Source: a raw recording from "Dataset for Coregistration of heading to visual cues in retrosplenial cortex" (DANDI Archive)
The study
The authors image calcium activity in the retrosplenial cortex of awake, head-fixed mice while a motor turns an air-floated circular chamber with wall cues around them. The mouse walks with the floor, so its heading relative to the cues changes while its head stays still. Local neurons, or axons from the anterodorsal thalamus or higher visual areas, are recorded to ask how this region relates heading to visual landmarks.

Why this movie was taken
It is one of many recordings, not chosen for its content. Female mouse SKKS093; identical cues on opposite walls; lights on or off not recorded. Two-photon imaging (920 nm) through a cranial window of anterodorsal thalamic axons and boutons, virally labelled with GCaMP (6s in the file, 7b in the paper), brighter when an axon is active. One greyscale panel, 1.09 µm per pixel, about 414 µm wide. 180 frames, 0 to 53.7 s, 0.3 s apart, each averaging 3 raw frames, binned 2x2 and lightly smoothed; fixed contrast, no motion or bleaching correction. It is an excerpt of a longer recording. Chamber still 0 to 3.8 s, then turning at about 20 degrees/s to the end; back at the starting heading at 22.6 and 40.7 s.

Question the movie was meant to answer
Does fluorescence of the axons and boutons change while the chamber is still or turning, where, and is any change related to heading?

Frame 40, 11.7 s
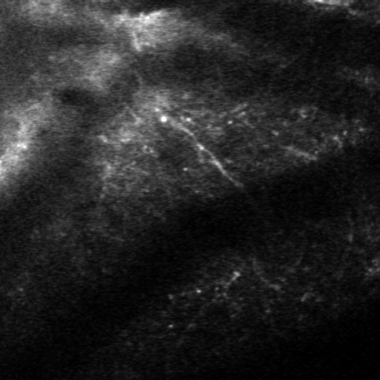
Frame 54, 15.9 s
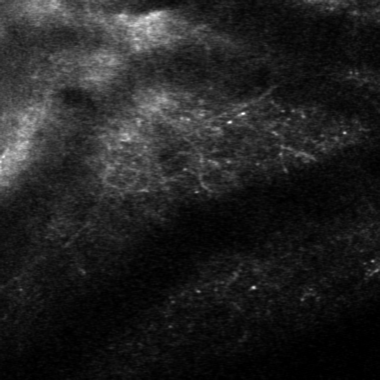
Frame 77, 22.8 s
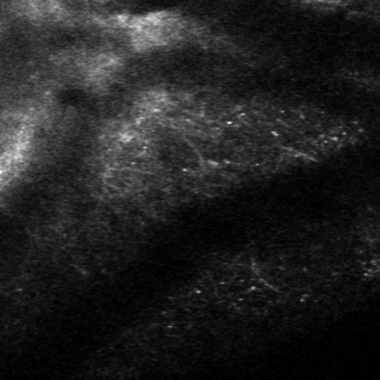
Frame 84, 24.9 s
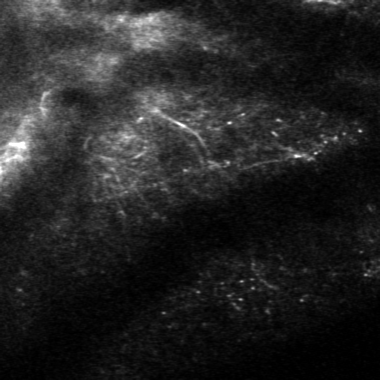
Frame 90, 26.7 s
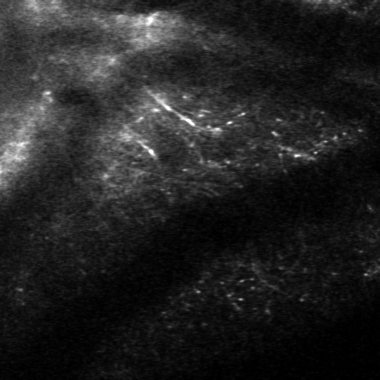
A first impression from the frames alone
Three separate processes each recur after about 27 to 28 s, close to one and a half turns, when the symmetric cues give the same view. The beaded axon stands out from about 6.0 s and again from about 33.0 to 33.6 s. The dense-zone branched process appears at about 8.4 s and again at 36.3 to 36.6 s. The 45 µm curved fibre is seen at 22.8 s and again at 50.4 s. A turn lasts about 18 s, so these intervals are close to 1.5 turns: opposite heading, but an equivalent view because opposite walls carry identical cues. The notes compare headings one process at a time and miss the shared interval. In both passes the order is also similar: long segment, beaded axon, dense-zone process. A view-driven response gated by slow state is possible. So is a slow return of the same focal plane, or a network state with its own period of about 27 s. All three were missing at most half-turn and whole-turn passes, the curved fibre was also seen near 9 to 12 s, and the match was found after looking, so chance remains likely.

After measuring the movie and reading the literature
Repeat flashes of thalamic axons: shared rhythm unproven
A few thalamic nerve fibres really do light up twice about 28 seconds apart while the chamber turns, but among all fibre pieces that light up twice this interval is no commoner than chance, so a response to the repeated view of identical walls is not supported.

The needed tests that cannot be run here are the full recording, light against dark, asymmetric cues and a calcium-independent channel. The tests that could be run came out against a shared interval.

Axons from the anterodorsal thalamus should each fire when the animal faces one direction, so with the chamber turning at 20 degrees per second each should brighten every 18 s. The first reader saw three processes that instead brightened twice 27-28 s apart, close to 1.5 turns, and suggested a response to the same view, because opposite walls carry identical cues.

Two of the three are clear. The dense-zone branched process rises at 8.1 and 36.6 s with the same branches, and the beaded axon at 5.7 and 33.3 s, although its peaks are 31.5 s apart; both are near baseline one turn after the first peak. The curved fibre is weak and has similar bumps at other times.

Looking more widely gives mixed signs by hand and none without selection. Measured by highest peak, all six recurring processes that I drew lie at 1.38-1.56 turns, which favours the claim. But two of them first reappear after 21 s, one first flashed while the chamber was still, and three more fire only once. Among automatically chosen strong ROIs, 4 of 29 with two bouts repeat near 1.5 turns, against 3.3 by chance (p=0.43), and the spread of intervals is no tighter than chance. Population similarity over 63 ROIs is best at 540 degrees but not significant (p=0.62). Shuffled data also tend to peak there (quartiles 475-620), because half of a 54 s clip is 27 s. So excerpting alone can produce the match. The population test is weak if only 10-20 % of ROIs share the cycle, so a small subgroup is not excluded. None of four other axon movies repeats it robustly.

The symmetric-view reading fits worst: it predicts half-turn and whole-turn responses, which are small or absent, and the source paper reports these axons as unimodal with such cues. Focus cycling is unlikely but not excluded.

If a subgroup does share a slow cycle, an under-rotating compass is the better reading. The nearest paper opened, on rat anterodorsal cells, reports underestimation of a few degrees per second; thalamic compass signals also drift in darkness. Block timing suggests that this clip may begin a dark block, but that is inference. Seen: individual bouts. Untested: their cause. My verdict: real axon bouts, with an interval match best explained by selection and clip length.

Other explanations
1. Under-rotating internal compass, updated at about 0.65 of true speed. About 19 %. For: one-turn misses, kept order, 6 of 6 hand-drawn processes at 1.38-1.56 turns; the paper reports these axons as unimodal. By raw-frame arithmetic the clip starts the sixth 120 s + 5 s block, dark if light and dark strictly alternated from a light first block (inference; the file does not say). Against: the unselected counts and population test are at chance, many processes fire once, no such lag in the same mouse's other recording.
2. View-driven response to identical cues. About 4 %. Needs half-turn and whole-turn responses: those are 0.24 or less in the three named processes; pooled recurrence at multiples of 180 deg is at chance (p=0.60).
3. Return of the focal plane. About 5 %. Residual shifts are small, neighbours stay visible while single branches switch. Against dismissing it: broad structure similarity has a weak hump at 24-27 s (0.006 against -0.16 at 9 s), and no calcium-independent channel exists.
4. Ultraslow network state with its own period. About 5 %. Fewer than two cycles in the clip; not testable here.

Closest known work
Nearest: PMC9770022 (opened). Rat ADN head direction cells underestimate speed by about 4-5 deg/s in the first six head-fixed passive rotations, in light and dark alike. Same: ADN, head-fixed rotation, firing shifting later. Differs: restrained rats physically rotated at about 180-195 deg/s; a few percent, not the roughly one third needed here. What would be left as new is only a large slowing in walking mice turned by a chamber, which is not shown.
PMC10060160 (opened): mouse thalamic compass drifts in darkness and after cue rotation; freely moving, no 1.5-turn recurrence.
PMC10932540 (opened): ADN and RSC drift together in darkness; tetrodes, no chamber rotation.
PMC10082791 (opened): source; ADN axons unimodal under symmetric cues.
PMC9761682 (abstract only): environment symmetry drives multidirectional retrosplenial cells in rats; not thalamic axons.
PMC10781645 (abstract only): minute-scale entorhinal sequences; a lead for rival 4.

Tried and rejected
- Pixel lag hump at about 26 s: inside surrogates after ROI de-duplication.
- Bout-interval histogram: 3 pairs in each of the 480-540 and 540-600 deg bins against 1.9 and 1.5 expected; fraction at 490-590 deg 0.17 against 0.10, p=0.11. This leans toward the claim but is not significant.
- Sequence preservation: rho 0.24, p=0.51, n=10; weak, since the detector missed visible pairs.
- Lights from light leak: no interpretable step in the main clip.
- 560 deg peak in rec_16005574: not accepted (stricter merging removes it; banded movie).
- Comparing axon co-activity between the two recordings of this mouse: script failed on mask sizes, not rerun. A check gave no output and was rerun smaller.
- Excerpting: a 53.7 s clip favours lags near 27 s, so it can produce the apparent 1.5-turn match. Averaging 3 frames, 2x2 binning and smoothing cannot produce repeats tens of seconds apart (inference).
- Cannot be run: darkness, asymmetric cues, other speeds, calcium-independent channel, full recording.

